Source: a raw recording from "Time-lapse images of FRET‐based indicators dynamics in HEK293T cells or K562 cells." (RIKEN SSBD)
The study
Clustered protocadherins are cell-surface adhesion proteins involved in neuronal self-recognition. FRET indicators for their binding between cells were tested in live human HEK293T cells, comparing original with optimized linkers and matched with mismatched protocadherin pairs.

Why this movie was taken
It is one of several close-ups of a matched pair with optimized linkers. Two separately transfected populations were mixed and imaged 24 h later: one expresses mouse γB2 with the donor mTurquoise2 in EC1, the other γB2 with the acceptor Venus in EC5, both lacking the intracellular domain. Top, cyan: donor (405 nm excitation). Bottom, yellow: acceptor excited directly at 515 nm, not a FRET channel. Both panels show the same 27.6 x 7.2 µm field, one confocal plane; 60 frames, about 1.05 s apart, 0 to 62.2 s. Between frames 10 (9.5 s) and 11 (10.6 s), a brief 515 nm pulse was aimed at an undrawn 2.8 µm circle, about 27% from the left and 44% from the top of each panel, to bleach Venus. In this assay, donor brightening there would indicate FRET. Lightly smoothed, enlarged 3x, fixed contrast per channel; no drift or fading correction; the brightest pixels saturate. Temperature unknown.

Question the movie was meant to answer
Do donor and acceptor signals at the contact change after the pulse, inside and outside the targeted circle, and how over time?

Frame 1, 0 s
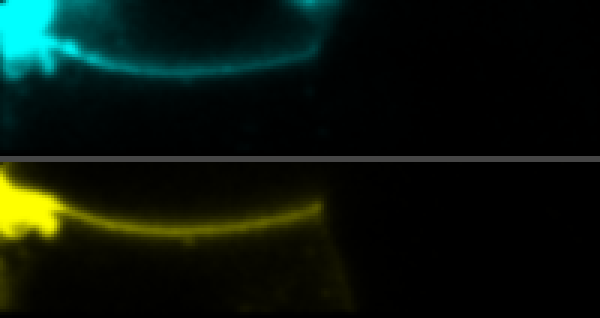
Two HEK293T cells meet here, the γB2-mTurquoise2 donor cell above and the γB2-Venus acceptor cell below. In structural work on clustered protocadherins, EC1 to EC4 of molecules on opposing cells pair antiparallel, EC1 against EC4 and EC2 against EC3. That would set mTurquoise2 in EC1 near Venus in the partner's EC5, within the few nanometres FRET needs. Removing the intracellular domain should leave this extracellular recognition intact, and in other work often improves surface delivery.

Before the pulse, both proteins already line the shared border, forming matching thin arcs that end together where the cells part. Beyond that point Venus drops sharply along the acceptor cell's free edge, which suggests that trans binding traps γB2 at the contact. The dense, saturated mass at one end contains both proteins; it could be a larger or folded contact, or material taken up by a cell, and its clipped signal hides modest changes.

Overlap at light-microscope resolution does not prove binding. The pulse will bleach Venus midway along the arc: if Venus is draining energy from bound donors, mTurquoise2 should brighten there but not in unbleached contact. Later Venus recovery would report how freely γB2 exchanges.

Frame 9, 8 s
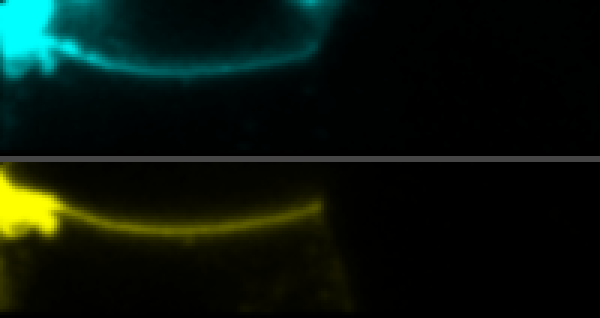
The contact held its shape through these 8 s before the pulse. The γB2-mTurquoise2 and γB2-Venus arcs keep the same course and the same end point where the cells part. Neither the arc nor the dense mass visibly grows or shrinks, so the two cells are neither spreading their contact nor peeling apart on this timescale.

Stable arcs of γB2 at the border do not mean the molecules are still. They could be locked in a trans-bound lattice, as a related γ-protocadherin lacking its intracellular domain forms between HEK293 cells (PMC11830823), or diffusing and exchanging with gains matching losses. Steady imaging cannot separate these, but Venus recovery after bleaching could help.

Venus along the arc does fade slowly, by roughly 4 to 9%, probably because each 515 nm scan bleaches a little of it, while mTurquoise2 stays within a few percent. Any sudden local Venus loss or donor gain after the pulse would still stand out from this slow trend. The saturated mass cannot provide that baseline.

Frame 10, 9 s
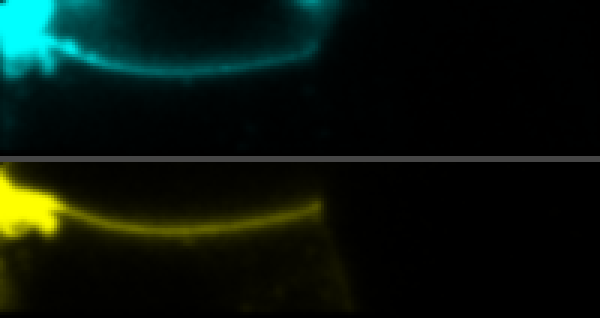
The contact did not visibly change over this last second before the pulse. γB2-mTurquoise2 and γB2-Venus still line the shared border along the same course, and the slightly thinner, dimmer look of the donor arc is no more than frame-to-frame flicker. The donor is therefore at a steady level and Venus, still fading by only about 1% per second, is close to one, so this is the reference state for whatever follows.

The donor cell also holds a patch of γB2-mTurquoise2 away from the border, above the end of the contact, with no matching Venus. It is probably γB2 in internal membranes or on another stretch of surface. Without a Venus partner nearby, those donors should not be quenched by FRET. They also lie outside the target, so an abrupt brightening there at the same moment would point to a focus or illumination change rather than released FRET. The patch drifts slowly in brightness by itself, so only a step at the pulse would count.

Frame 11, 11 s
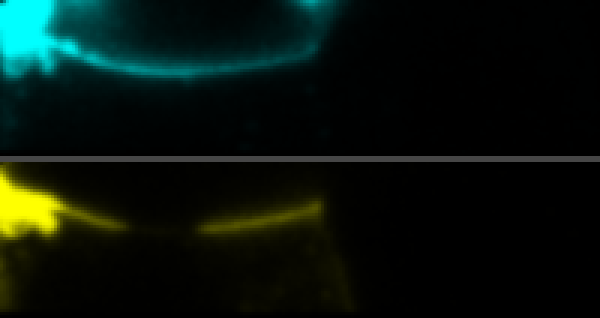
The pulse destroyed almost 90% of the Venus signal along the middle of the contact, and the γB2-mTurquoise2 facing it became about 30% brighter. This is what FRET predicts: bound donors that had been passing energy to Venus in the partner cell now emit it themselves. The donor gain is graded like the Venus loss. Between the target and the dense mass, where stray pulse light cost Venus about a quarter of its signal, mTurquoise2 rises only about 5%. Toward the end of the contact, where Venus survives, it is nearly unchanged, as is the Venus-free donor patch above it, which argues against a general focus or illumination shift.

Because each fluorophore was expressed in a different cell, the gain supports γB2 binding across the contact. A donor-like photoproduct of Venus, or photoactivation of the donor, would follow the pulse light in the same way; light at the YFP excitation wavelength raised CFP and Cerulean by 10 to 15% in other work (PMC3072413). Only donor-only bleaching could exclude these.

The Venus gap is about 3.5 µm long, wider than the target, with fairly sharp ends. Little unbleached γB2-Venus has entered yet, though one second is too short to tell trapped from mobile molecules.

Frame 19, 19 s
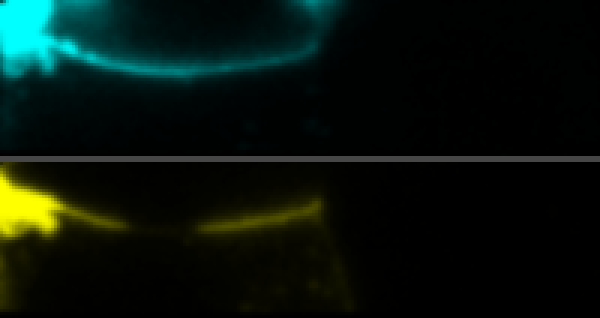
Bleached γB2 stays where it was hit: 8 s later the Venus gap is still almost empty, about as long as before, and its ends remain fairly sharp. For comparison, transferrin receptor, a mobile membrane protein, refills half of a 1 µm-radius bleached spot in about 12 s in HEK293T cells (PMC6026700), and similar mixing should already have begun to blur these ends. Most γB2-Venus at the contact is therefore probably held by trans binding, perhaps in a lattice with cis neighbours, although crowding could also slow it.

A faint signal worth about 3% of the original Venus did return to the gap within the first few seconds and then stopped rising. It is uniform rather than advancing from the ends, so it probably reflects Venus leaving a reversible dark state, or a very small mobile fraction.

The γB2-mTurquoise2 facing the gap stays brighter throughout, with no decline. This fits donors whose bound partners remain in place but can no longer accept energy, since almost no fresh Venus arrives to quench them again. This persistence makes flicker unlikely, but it does not exclude a stable donor-like photoproduct of Venus.

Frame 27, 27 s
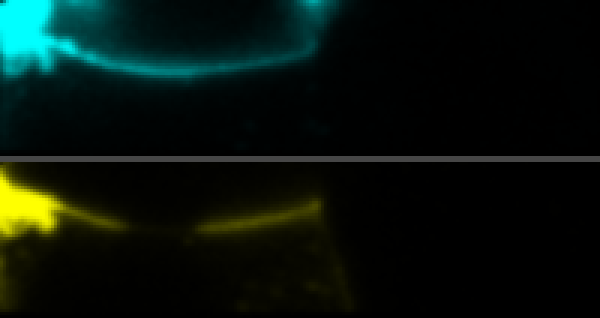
The contact barely changed over these 8 s, and that stability is informative. About 17 s after the pulse, the γB2-Venus gap is still nearly empty, with the same length and similarly sharp ends. Lateral exchange that blurs each end by less than roughly half a micrometre implies an effective diffusion of about 0.01 µm²/s or less, slow for a membrane protein. The faint glow inside the gap is no longer rising, so delivery of new Venus from internal stores is also undetectable on this timescale. Trans binding, probably with cis clustering, remains the likeliest cause.

γB2-mTurquoise2 facing the gap stays bright, as expected while its partners remain dark. This does not show that the donors are immobile too: a donor swapped in from elsewhere would also face bleached Venus and be unquenched. The sustained gain therefore mainly reports an immobile acceptor side and leaves donor mobility open.

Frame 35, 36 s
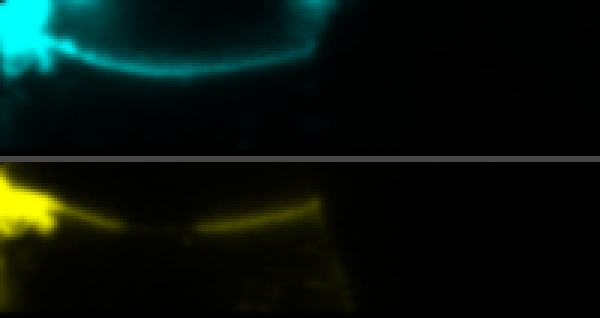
The contact again held without a resolvable change in its pattern, so γB2 is still locked in place about 26 s after the pulse. The γB2-Venus gap keeps its length and its position relative to the end of the contact. The mark therefore shows that the acceptor membrane is not sliding along the border, as well as not mixing: blur below about half a micrometre now implies an effective diffusion near 0.005 µm²/s or less. Trans binding with cis clustering remains the likeliest cause.

The gap's centre also stays dark. Fluorescent proteins including YFP can return from reversible dark states within seconds in other work (PMC4169462), so apart from the few percent that returned early, Venus here was destroyed, not just switched off.

γB2-mTurquoise2 facing the gap remains bright, with only flicker-sized variation, consistent with donors still lacking a working acceptor. The surviving Venus on either side has dimmed steadily, by about 15% since the pulse, probably from imaging light; with no exchange at the contact, nothing replaces what each scan bleaches.

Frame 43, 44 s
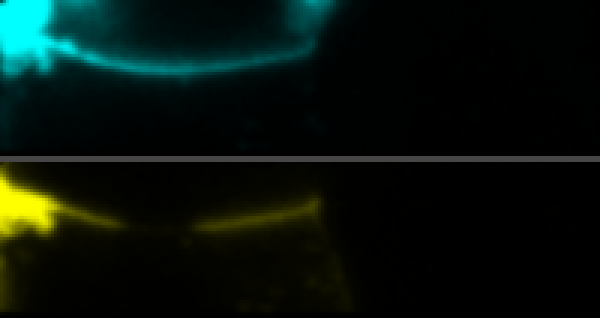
The contact did not visibly change: about 34 s after the pulse, the γB2-Venus gap keeps its length and fairly sharp ends, and the facing γB2-mTurquoise2 stays bright. The acceptor side is therefore still not mixing measurably, and donors there probably still lack a working FRET partner.

This need not mean that each trans bond lasts this long. In other work, isolated clustered protocadherin trans dimers are fairly weak, about 22 µM for γB2 (PMC5106212), so single bonds probably break and re-form. Many bonds held together by cis neighbours, with rapid rebinding in the narrow cleft, could hold γB2 in place even so. The gap reports the mobility of the whole assembly, not the lifetime of one bond.

The donor patch off the contact flared for a few seconds and then faded at its upper part, perhaps as membrane carrying γB2-mTurquoise2 passed through the focal plane, while the arc did not follow. The patch is therefore a useful control only for the moment of the pulse, when it was steady, and not for later slow changes.

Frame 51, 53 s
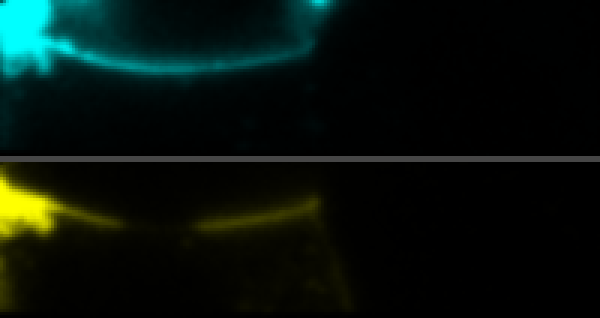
The contact again shows no resolvable change, while the donor cell's membrane close by keeps moving. About 43 s after the pulse, the γB2-Venus gap is still nearly empty, with unchanged length and fairly sharp ends, and γB2-mTurquoise2 facing it varies only within flicker. The acceptor assembly therefore remains locked, and its donors probably still lack working FRET partners.

Above the end of the contact, the γB2-mTurquoise2 patch flared again at about 45 to 48 s, this time with a second lobe reaching toward the contact. The lobe then dimmed, leaving a compact bright spot at the field's edge, probably because a membrane fold or vesicle shifted in or through the focal plane. The end of the contact does not move with it, so the border neither zips further nor peels despite this nearby activity.

Trans binding remains the likeliest anchor, but this movie never bleaches unbound γB2-Venus on the free edge, so it cannot show how mobile that pool would be without a partner.

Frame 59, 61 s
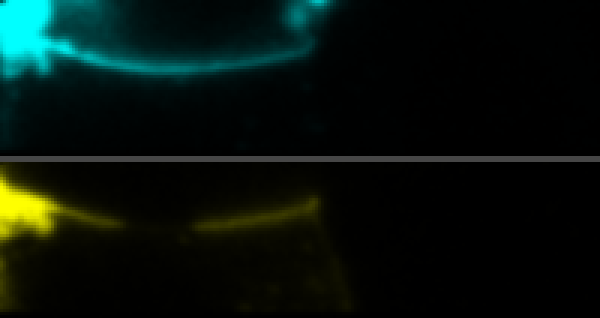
The donor cell's membrane near the end of the contact is still moving, while γB2 at the border stays locked. From about 57 s, a second compact γB2-mTurquoise2 spot sharpens beside the one at the field's edge, where the patch had dimmed. This is probably a vesicle or membrane fold entering the focal plane. It has no matching Venus, and the contact's end does not shift with it.

About 51 s after the pulse, the γB2-Venus gap keeps its length and fairly sharp ends. Blur below half a micrometre now implies an effective diffusion near 0.0025 µm²/s or less, consistent with a trans-bound, probably cis-clustered assembly.

The γB2-mTurquoise2 facing the gap remains bright, as expected while fresh acceptor stays out. The local, lasting donor gain therefore supports FRET across the contact, but mismatched-pair and donor-only bleaching controls are needed to exclude crowding and a Venus photoproduct.

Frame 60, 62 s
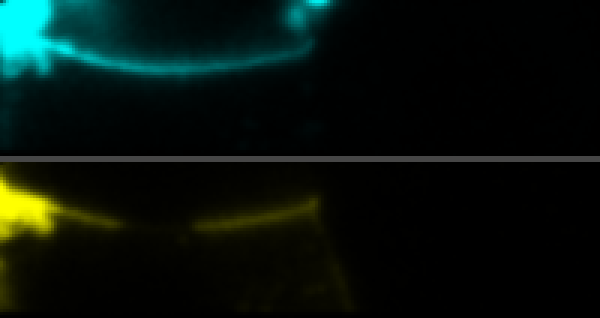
The contact did not visibly change in this last second: the γB2-Venus gap, about 52 s after the pulse, keeps its length and ends, and the facing γB2-mTurquoise2 stays within flicker.

Over the whole movie, the response was therefore a single step. Venus loss and a donor gain of about 30% were both present in the first frame after the pulse, then held, with only about 3% of the Venus returning inside the target. An immediate step fits FRET, since donors regain their emission as soon as bound acceptors are destroyed, without any molecule having to move; an instant photoproduct would be just as fast. The plateau fits acceptors held in place, probably by trans binding and cis clustering.

Where Venus survived there was no matching step. Instead, Venus there faded to about 60% of its starting level while the donor crept up by 6 to 9%, perhaps because imaging slowly bleaches acceptors and frees their donors too.

The movie cannot say what fraction of γB2 is bound: donors without a nearby Venus also lie in the arc and dilute the gain.

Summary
Two HEK293T cells share a contact where γB2-mTurquoise2 on one cell and γB2-Venus on the other accumulate, probably through antiparallel trans binding. From 0 to 9.5 s the donor arc was steady within a few percent, while Venus faded by about 8%. By 10.6 s the pulse had removed almost 90% of the Venus signal from about 3.5 µm of contact, and the facing mTurquoise2 was about 30% brighter, as expected if bound donors lost their FRET acceptors. The donor gain followed the Venus loss along the arc, including a small gain where stray pulse light bleached Venus only partly.

The gap stayed nearly empty, with equally sharp ends, to 62 s. Bleached γB2-Venus therefore barely exchanged, probably because trans bonds and cis clustering anchor it, although crowding could contribute. A related γ-protocadherin without its intracellular domain forms an ordered lattice between HEK293 cells (PMC11830823).

The contact, the gap and the spots inside the acceptor cell all moved together by about 0.2 µm after the pulse. Donor-cell membrane near the end of the contact kept rearranging, with flares at about 41 to 48 s and a second spot from about 57 s.

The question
Largely answered for this contact. Inside the target, Venus dropped by almost 90% between 9.5 and 10.6 s. About 3% of it returned within a few seconds, then nothing more. mTurquoise2 there rose by about 30% at 10.6 s and held that level to 62 s, with no significant decline. Outside, toward the contact's end, Venus survived the pulse and then lost about another 30% by 62 s, for a total of nearly 40% since the start. Donor there showed no step but crept up by 6 to 9%. The dense mass is saturated and uninformative.

This supports FRET across the contact. A 30% gain corresponds to an apparent efficiency of roughly a quarter, only an estimate because out-of-focus signal and unpaired donors are included and some Venus survived. The late donor level is the balance of donor bleaching and slow acceptor loss, which this movie cannot separate. Mismatched-pair and donor-only controls are needed to exclude crowding, a Venus photoproduct and donor photoactivation.

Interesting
1. The donor crept up outside the target as imaging faded Venus there. This could be FRET being released slowly by the imaging light itself. Confidence is low, because the rise is small and focus or nearby moving membrane could add to it. Imaging the donor alone, without 515 nm scans, would test this.

2. A small bump lies beneath the arc on the acceptor side, with signal in both channels, and at least two faint spots deeper in that cell also show both, although the acceptor cell's free edge shows no donor signal, so Venus is not simply leaking into the donor channel. The acceptor cell may be pulling in γB2 together with its bound partner (trans-endocytosis). Confidence is low to moderate, because autofluorescence would look similar. Untransfected acceptor cells, endocytosis inhibitors and z-stacks would help.

3. Venus-free γB2-mTurquoise2 spots changed near the contact's end while the contact neither zipped nor peeled. They could be vesicles carrying γB2 or membrane ruffles. The movement itself is fairly certain, but its identity is not. Faster 3D imaging with a membrane dye and a pH-sensitive surface tag would distinguish them.

